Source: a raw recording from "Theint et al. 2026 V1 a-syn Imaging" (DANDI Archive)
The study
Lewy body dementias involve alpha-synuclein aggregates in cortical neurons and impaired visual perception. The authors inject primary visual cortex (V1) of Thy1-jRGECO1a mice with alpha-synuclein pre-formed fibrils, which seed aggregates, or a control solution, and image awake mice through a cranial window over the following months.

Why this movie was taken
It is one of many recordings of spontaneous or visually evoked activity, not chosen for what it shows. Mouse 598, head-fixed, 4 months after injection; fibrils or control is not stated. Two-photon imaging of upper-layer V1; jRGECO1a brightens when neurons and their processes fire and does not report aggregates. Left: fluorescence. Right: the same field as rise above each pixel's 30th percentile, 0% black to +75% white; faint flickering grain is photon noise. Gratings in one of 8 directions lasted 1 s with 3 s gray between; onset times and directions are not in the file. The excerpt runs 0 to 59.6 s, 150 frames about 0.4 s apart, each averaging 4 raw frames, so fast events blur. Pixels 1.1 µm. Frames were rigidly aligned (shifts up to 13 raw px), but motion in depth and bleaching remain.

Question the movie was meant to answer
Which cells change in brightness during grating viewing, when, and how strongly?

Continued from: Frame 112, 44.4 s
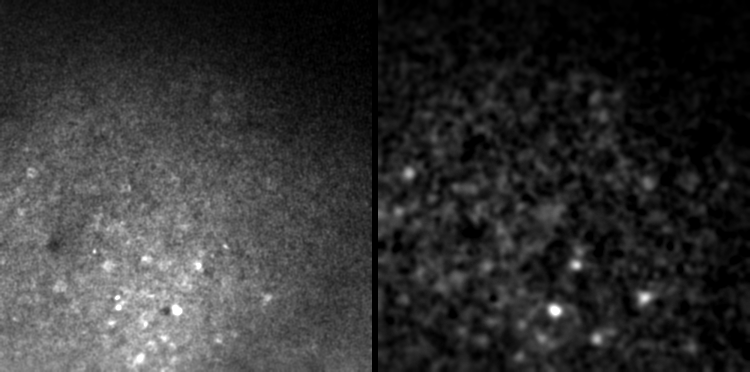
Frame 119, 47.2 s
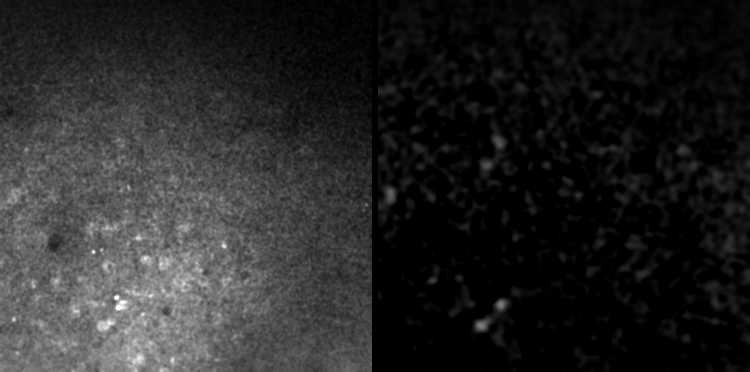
The network falls into a quiet state, in which individual neurons still fire in turn. The neuropil is low by 44.8 s and stays so. The cell bordering the small vessel-like gap drops from saturated to moderate by then but keeps a ring outline, which favours calcium clearance over a simple loss of focus.

A cell to the gap's lower right is strongest at 44.8 s and weakens by 45.2 s, and a cell above the gap peaks at 45.2 s and is faint by 45.6 s. Both bodies remain visible, so brief bursts are likely. At 46.4 s two mid-field ring cells are strong. The right one is the isolated ring neuron seen since the start; it weakens by 46.8 s with its ring intact, while the left one peaks at 46.8 s and fades by 47.2 s. The paired landmark dots stay sharp, and neither burst falls at a glow, so this is staggered spontaneous firing without a shared volley.

A third dot joins the landmark pair from 45.6 s, and a cell below enlarges at 47.2 s, so slight depth drift probably contributes there. No shared rise has begun by 47.2 s, which fits a 4 s cycle whose last glow peaked at 43.6 s.

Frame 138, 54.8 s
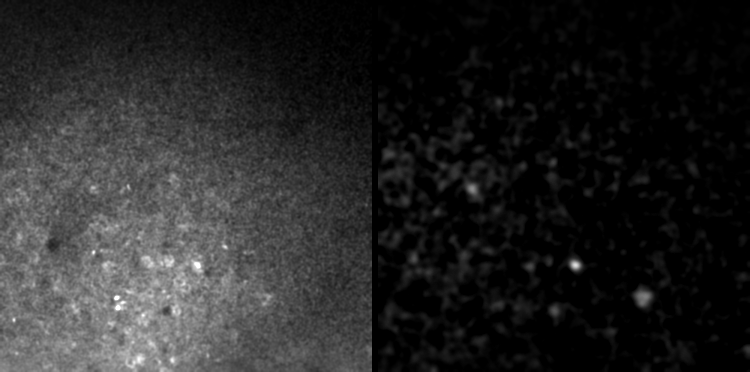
Cortical activity builds to a shared rise at 49.2 s, then falls into the deepest quiet of the clip. The glow returns at 47.6 s and the neuropil climbs slowly from 48.0 s. It peaks at 49.2 s, when about five cells around the small vessel-like gap and further left are strong together with the landmark dots sharp. Peaking 1.6 s after the glow, this rise is late for a simple grating response. Most of these cells collapse by 49.6 s, and by 50.0 to 50.4 s the neuropil is about 15% below its typical level, staying low to 51.2 s. The dots keep their full brightness, so less light is not the cause; a broad drop in ongoing activity is likely, perhaps with slight depth movement.

The glow at 51.6 s comes with a sharp recovery: the isolated ring neuron saturates at 51.6 and 52.0 s and fades by 52.4 s, and the gap-edge cell and others join. This is a convincing candidate grating response. The neuropil sinks again from 52.8 to 53.6 s.

The compact cell to the gap's upper right, the one that was persistent at the start, is raised through most of 51.6 to 54.8 s, by continued firing or because its depth has returned. The gap-edge cell is strong again at 54.4 s, probably another burst.

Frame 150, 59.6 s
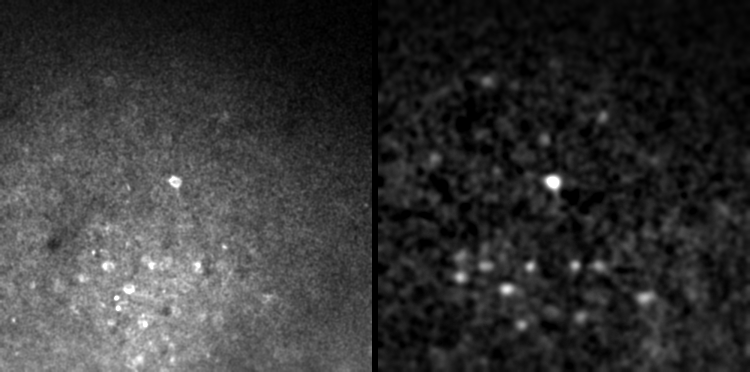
Cortical activity passes through two brief shared rises, with a few neurons firing in turn between them. The neuropil rises with the glow at 55.6 s, peaks at 56.0 s at about 6% above its typical level, is low by 56.4 s and rises equally at 59.6 s with the next glow. Both fall on the 4 s beat present throughout the clip, so gratings are the likely drive.

The clearest firing is in the isolated mid-field ring neuron: its calcium rises from 56.0 s, is strong through 56.4 s, falls unevenly to rest by 58.4 s, recovers at 58.8 s and saturates at 59.6 s. Its ring stays visible and the paired landmark dots stay distinct, favouring repeated bursts, two of them at gratings and one, at 58.8 s, before the second. Its lower-left neighbour is strong only at 58.0 s, when this neuron is weak, so the two fire at different times.

A cell left of and above the dots climbs from 55.2 s, is near saturation at 55.6 s and fades within 0.8 s. Many cells join at 59.6 s, but several rings sharpen together and the third dot disappears, so slight depth movement probably adds to that recruitment.

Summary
Upper-layer V1 pyramidal neurons fire in brief, sparse bursts. Calcium enters with spikes and is largely cleared within 0.4 to 0.8 s here, in keeping with the fast decay known for Thy1-jRGECO1a (PMC6181368), while surrounding axons and dendrites give a pooled neuropil signal. Three kinds of activity mix. Shared rises recur every 4 s from beginning to end, peaking near 4.4, 8.0, 12.0, 16.0, 19.6, 28.0, 31.6, 35.6, 40.0, 44.0, 52.0, 56.0 and 59.6 s, strongest at 4.4, 19.6 and 44.0 s and hardly visible at 24 s. Other rises fall off this beat (6.0, 18.4 to 19.2 and 49.2 s). Individual neurons also fire in turn: the isolated ring neuron bursts off the beat at 2.8, 14.0 and 46.4 s, and two mid-field ring cells are active at 46.4 to 46.8 s. Depth movement repeatedly changes which cells are in view, most at 19.6 s. Whole-field dips at 8.8, 17.6, 29.2, 50.0 to 51.2 and 52.8 to 53.6 s leave the landmark dots undimmed, so they probably reflect less shared activity rather than less light. Neuropil averages about 9% above its typical level in the first 8 s and about 5% below it after 50 s; declining tonic activity, bleaching or drift could cause this.

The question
Partly answered. A faint glow, strongest at 3.6 s and every 4 s after it in all 15 cycles, appears equally in almost unlabelled tissue and so is probably stray light from the stimulus screen. It is not a logged trigger, but it supplies likely grating times. The neuropil response peaks about 0.4 s after it, typically 3 to 10% and up to about 16%. The number of raised cells rises from about 3.7 per frame between gratings to 6.7 around them, a difference that random timing did not reproduce. Even in the stable stretch from 22 to 42 s it rises from 1.5 to 4.3. Other grating recordings in this dataset show the same 4 s rhythm; the three spontaneous ones checked show no peak at exactly this period. The clearest responders are a far-left-edge neuron, which rises at six successive gratings from 19.6 to 39.6 s and then stops; one of the cells beside the large vessel-like gap at 24.0 and 27.6 s; and the isolated ring neuron at 4.0, 8.0, 20.0, 51.6, 56.0 and 59.6 s, often reaching the +75% ceiling. Directions are unknown, so tuning cannot be assigned, cells at 19.6 s are confounded by movement, and nothing here identifies fibril effects.

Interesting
1. Similar cells are active at 0.0 and 59.6 s, including the isolated ring neuron and the compact cell below it. They could form a recurring ensemble, but the compact cell is faint from about 6 to 51 s except near 20 and 44 s, when the plane moved, so return of the same depth is the simpler explanation for it. Confidence in an ensemble is low. Volumetric imaging with repeated directions would test this.

2. Neuropil can respond with few strongly active cell bodies, as at 16.4 and 35.6 s. In other mouse V1 recordings neuropil responds to gratings more reliably than somata (PMC5519560), so incoming axons and dendrites may carry the response when local firing fails, although active cells could lie outside the plane. Confidence is moderate for the mismatch, low for its cause. Separate indicators in long-range axons and local neurons would test it.

3. The rise at 18.4 to 19.2 s begins with tissue movement and no glow, whereas those at 31.6, 35.6 and 40.0 s follow the glow with sharp landmarks. Running or arousal may drive one class and gratings the other, adding together at 19.6 and perhaps 44.0 s. Confidence is moderate that two classes exist, low for their causes. Running and pupil records, logged stimulus times and a calcium-independent reference fluorophore would separate them.

